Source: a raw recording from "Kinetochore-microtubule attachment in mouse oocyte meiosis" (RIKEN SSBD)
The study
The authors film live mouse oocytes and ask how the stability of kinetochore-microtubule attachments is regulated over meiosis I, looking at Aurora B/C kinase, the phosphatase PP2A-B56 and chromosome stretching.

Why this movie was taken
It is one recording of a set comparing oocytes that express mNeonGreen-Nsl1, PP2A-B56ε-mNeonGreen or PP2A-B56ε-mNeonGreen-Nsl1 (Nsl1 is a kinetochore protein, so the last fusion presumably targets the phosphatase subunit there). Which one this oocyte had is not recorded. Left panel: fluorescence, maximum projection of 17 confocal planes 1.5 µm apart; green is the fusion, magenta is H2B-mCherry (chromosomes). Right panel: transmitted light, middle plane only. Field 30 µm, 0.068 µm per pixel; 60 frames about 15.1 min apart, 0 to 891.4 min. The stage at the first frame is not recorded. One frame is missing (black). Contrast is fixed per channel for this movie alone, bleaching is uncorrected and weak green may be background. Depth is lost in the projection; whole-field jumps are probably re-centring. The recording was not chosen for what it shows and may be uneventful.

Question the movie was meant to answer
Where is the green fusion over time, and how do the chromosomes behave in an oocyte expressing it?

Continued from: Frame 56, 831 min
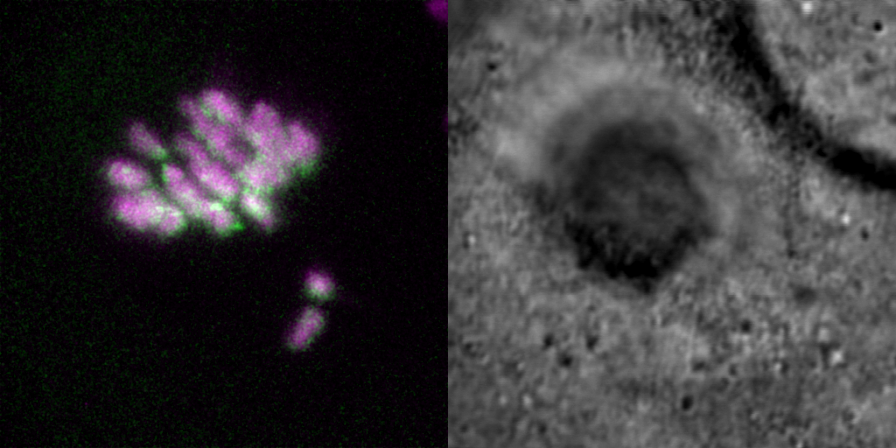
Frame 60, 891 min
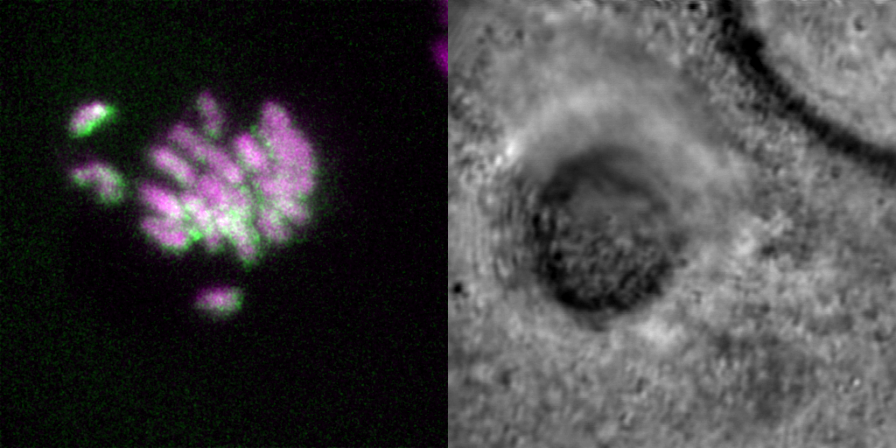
The oocyte is still failing to keep its chromosomes on the metaphase II-like plate, but the scattering is reversible and is not anaphase II. Both earlier strays move back together beneath the band by 861 min. By 876 min one has probably rejoined or overlapped it, leaving one stray about 2 µm away at 891 min. Meanwhile two rods appear beyond another edge, touching in a V at 876 min and about 4 µm apart at 891 min. They may be two escaped dyads or one dyad's separating chromatids; fusion at a free tip of the V argues somewhat against the latter.

Unstable attachments allowing loss and recapture would fit, with spindle rotation contributing. My inference of two strays settling at one pole is therefore weaker.

The fusion remains strong over the chromosomes, but mostly along their whole length rather than as discrete kinetochore puncta, and the escaped rods carry it too. The recording ends without two sister sets separating, and this localisation alone cannot identify the fusion.

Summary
In meiosis I, kinetochores pull homologous chromosomes toward opposite spindle poles while chiasmata hold them together; tension helps correct attachments persist. This oocyte left prophase arrest between 15 and 30 min, and its chromatin opened into bivalents by 121 min. Most outer bivalents kept their kinetochores facing inward until about 200 min; a few were stretched by 212 min and many by 242–257 min. By 287–302 min most had gathered into a broad band on a fibrous spindle.

Anaphase I began by 332 min, about 5 h after envelope breakdown, and a polar-body set appeared beyond the cell boundary from 378 min. The retained chromosomes compacted by 363 min and loosened again by 408–438 min without a visible nucleus re-forming. They formed a rosette by 483–529 min, most likely in metaphase II. From 695 min individual chromosomes left the main group and some returned. Sister sets had not separated by 891 min.

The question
The fusion moves with the cell cycle. It is weak at 0 min, forms kinetochore puncta that brighten through meiosis I, and at anaphase I partly leaves kinetochores while a bright H2B-free band forms at the cleavage boundary (332–408 min), probably the central spindle and then the midbody. It reloads by 438 min, then spreads along whole chromosomes: the chromatin-wide signal roughly triples from 438 to 740 min, with H2B rising far less, while puncta lose contrast. Probable polar-body chromosomes lack this arm signal. The chromosomes biorient, complete meiosis I, then fail to stay aligned (695–891 min).

The midzone pool leans toward a fusion that carries B56ε, since B56 acts at the anaphase central spindle in other cells and Nsl1 alone would be expected to stay on kinetochores. It appears in two of three other recordings. This does not identify the construct, and without an Aurora or attachment readout the movie cannot show whether the fusion altered attachment stability.

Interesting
1. Midzone and midbody fusion. If this is B56ε, the phosphatase may transfer from kinetochores to the central spindle at anaphase I, where it could oppose Aurora B/C. I am fairly confident of the structure, less of the cause. Compare the three constructs with a midzone marker such as PRC1, and remove the B56-binding sites.

2. Stretching before alignment. Bivalents elongated at 242–257 min, while scattered over about 25 µm, then gathered. Biorientation may therefore help drive congression. I am fairly confident of the order in this oocyte. Track kinetochore pairs in 3D with labelled microtubules, and test PP2A or Aurora B/C inhibition.

3. Fusion along the arms and late scattering. As the fusion spreads over metaphase II chromosomes, dyads leave and rejoin the plate. Spread phosphatase might weaken error correction, or overexpression, ageing or light damage might cause both. Another oocyte of this set, with much weaker arm signal, ends with a tidy plate, but one comparison proves little. Confidence is moderate for both events and low for a link. Relate arm signal to scattering across many oocytes, with tubulin and sister-kinetochore imaging.

